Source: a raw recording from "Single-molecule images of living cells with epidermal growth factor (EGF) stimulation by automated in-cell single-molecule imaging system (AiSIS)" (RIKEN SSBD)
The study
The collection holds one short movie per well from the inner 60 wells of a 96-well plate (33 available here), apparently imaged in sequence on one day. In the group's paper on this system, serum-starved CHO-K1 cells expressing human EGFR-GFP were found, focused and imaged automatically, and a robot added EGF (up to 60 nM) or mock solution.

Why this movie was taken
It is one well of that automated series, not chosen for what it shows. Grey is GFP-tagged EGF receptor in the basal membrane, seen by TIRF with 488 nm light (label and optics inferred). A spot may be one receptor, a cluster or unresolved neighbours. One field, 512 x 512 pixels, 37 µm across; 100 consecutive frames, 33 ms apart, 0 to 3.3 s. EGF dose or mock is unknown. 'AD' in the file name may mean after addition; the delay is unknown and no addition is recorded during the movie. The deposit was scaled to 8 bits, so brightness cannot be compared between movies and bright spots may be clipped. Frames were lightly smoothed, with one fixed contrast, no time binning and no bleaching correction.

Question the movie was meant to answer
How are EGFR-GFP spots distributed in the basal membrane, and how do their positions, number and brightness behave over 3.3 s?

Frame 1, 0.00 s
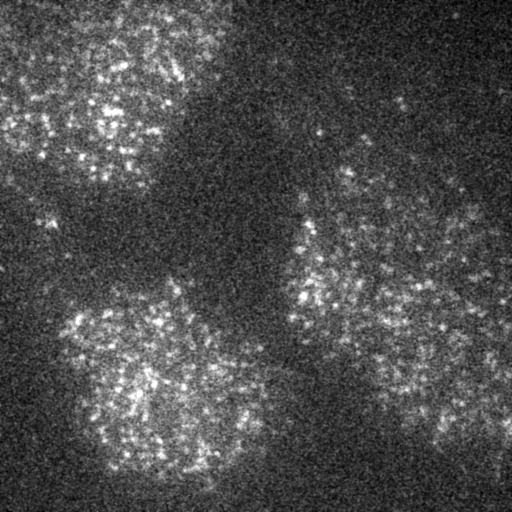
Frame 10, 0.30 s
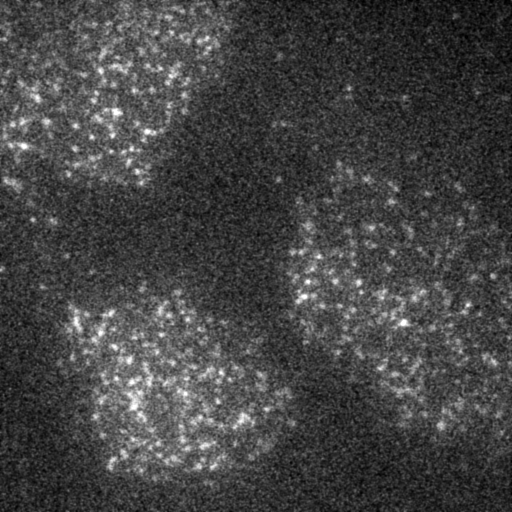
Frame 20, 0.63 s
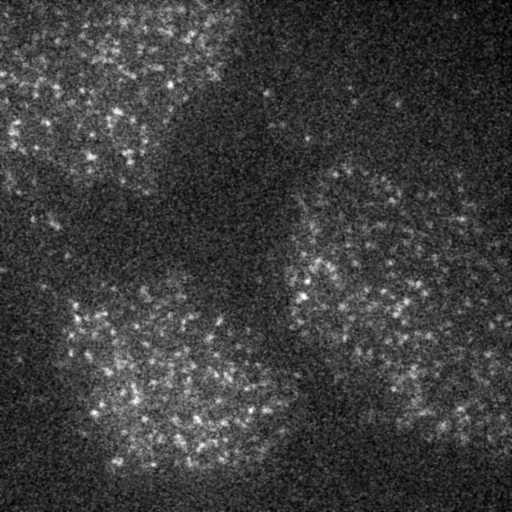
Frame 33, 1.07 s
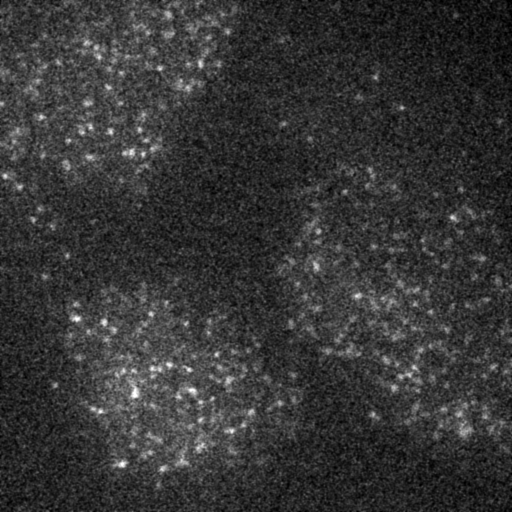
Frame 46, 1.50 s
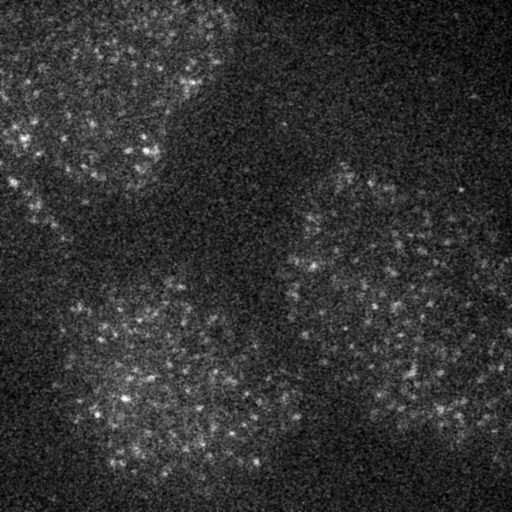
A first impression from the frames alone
Cell edges keep visible receptors while interiors lose theirs. Seen: by about 3 s the upper cell is outlined by spots and the right-hand cell keeps mainly a lower marginal band, while the interiors are sparse. The earlier measurement gives about 40% loss at the upper cell's edge against 70% deeper inside. Inference: unbleached receptors may enter from the dorsal or side membrane, making the margin a source of fresh receptors, which could be used to measure exchange around the cell edge. Edge trapping, tighter adhesion or uneven light are alternatives.

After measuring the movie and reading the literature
Rims of two cells keep more glowing receptors
As laser light faded tagged receptors over 3.3 seconds, the rim of two of three cells kept about 1.6 times the share of visible receptors that the middle kept; refilling by unfaded receptors from the rest of the cell surface, already reported for another membrane protein, is the likeliest cause but was not shown.

First, what failed or could not be run. Net inward flow, which the proposed mechanism needs, was not demonstrated: crossings are not significantly inward at any of six lines (p 0.07-0.76), though simulation shows the test is weak. The image-border control failed in the upper cell (0.57 against 0.34). Laser-power series, fixed cells, an illumination map and other wells were not available.

What is seen: in 2 of 3 cells, EGFR-GFP spots disappear more slowly in a rim 0.6-2 um inside the drawn outline than deeper in. The upper and right-hand cells each keep x1.64 as much at the rim; the lower-left cell shows x1.19 with an interval including 1. Pooled retention is 0.58 at the rim and 0.36 beyond 4 um. Spots simulated to bleach uniformly give at most about 1.5 in a single cell and 1.24 pooled (97.5% limits), so the two cells stand out. Against real interior strips the pooled excess is less unusual (p 0.03).

Could processing have made it? One fixed contrast, light smoothing and no time averaging act alike at rim and centre (inference). Clipping is confined to a few early pixels. Counting saturates in dense early interiors, which would hide the effect rather than create it (inference). Four thresholds, a noise-independent measure and early-only outlines agree in the pooled data. Uneven light is real: deep interiors keep 0.20 near the image centre and 0.51 at the corner. Yet rims keep 0.55-0.62 at every radius to 260 px, and shell-by-shell comparison leaves x1.56.

The cause is inferred. Rim spots are about as bright as interior ones late in the movie and at least as mobile, which speaks against weaker excitation and general trapping. Births balance losses better at the rim (0.92 against 0.85), but in the lower-left cell the difference includes zero. Influx of unbleached receptors from side or dorsal membrane would give this. Simulated with D of 0.12 it yields 1.22-1.29 on average, with a range that reaches the observed size; but in the profile fit that D is too slow, and two separate bleaching rates do about as well. I put influx at about 55%.

A HaloTag tracking paper already reports a brighter cell border, explained by basal bleaching and apical replenishment; PhotoGate rests on EGFR influx into bleached regions. The source paper does not discuss it in the passages read. Only the measured profile in two EGFR-GFP cells is added, mainly a caution for reading bleaching curves near edges.

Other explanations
1. Uneven illumination, about 15%.
For: bleaching is uneven. Deep-interior retention is 0.20 near the image centre and 0.51 at the far corner. The negative control failed in the upper cell: image-border strips retain 0.57 against 0.34 inside (right-hand cell 0.41 against 0.34). Strip null pooled p is only 0.03.
Against: the rim keeps 0.55-0.62 at every radius to 260 px, even where interiors keep 0.20; the effect survives quadratic and shell corrections; a simulated radial bleaching field gives 0.82-1.14 pooled.

2. Edge trapping or clustering, about 10% overall, more likely for the upper cell's patch.
For: the patch brightens late; the upper cell's rim band has slightly lower loss (1.96 per s).
Against: pooled rim spots are not slower, with fewer tracks over 1 s (0.07 against 0.15-0.17); removing the patch changes little.

3. Different adhesion or TIRF depth at the rim, about 10%.
For: the outermost 0.3-0.9 um is dimmer, and a separate rim bleaching rate fits.
Against: equal late brightness in the retaining band; tighter contact should bleach faster (established optics).

4. Edge movement or delivery from inside the cell, about 10%.
For: early-only outlines lie 1-3 px inside the all-frame outline, late ones about 1 px outside.
Against: at most about 0.3 um; early-only outlines give a similar gradient. Delivery from vesicles is untested.

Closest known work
Nearest: PMC11701368 (opened), long-term tracking with HaloTag ligands. With a covalent label the signal was higher at the cell border, attributed to bleaching of the basal membrane plus replenishment by diffusion from the apical membrane across the cell borders (Figure S4, not seen). Same: phenomenon and explanation. Different: a HaloTag7-tagged membrane protein, not EGFR-GFP. Left as new here: only a measured rim profile for EGFR-GFP in two CHO-K1 cells over 3.3 s.

PMC5234080 (opened): PhotoGate; unbleached mNeonGreen-EGFR enters a bleached region in COS7 cells. Same receptor and influx; the boundary is a chosen region, not the cell edge.

PMC10257147 (opened): TOCCSL simulations with diffusion across aperture edges. Same physics, artificial edge.

PMC6650801 (opened): EGFR-eGFP in CHO cells, D 0.11 to 0.07 um2/s on EGF, with FRAP; similar D, no cell-edge gradient in the passages read.

PMC6076334 (opened): source group's paper, D 0.11 um2/s before EGF; no edge analysis found.

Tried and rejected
A first intensity mask cut into the right-hand cell and counted the image border as cell edge; replaced. Border pseudo-edges, meant as a negative control, failed in the upper cell (0.57 against 0.34), so shell, polynomial, strip-null and simulation tests were added. Crossing counts: not significant; the first attempt crashed on an integer overflow. The inward displacement nearest the edge (28 nm per 133 ms) was not used, since reflection at the boundary gives it too. Fitting D is unconstrained.

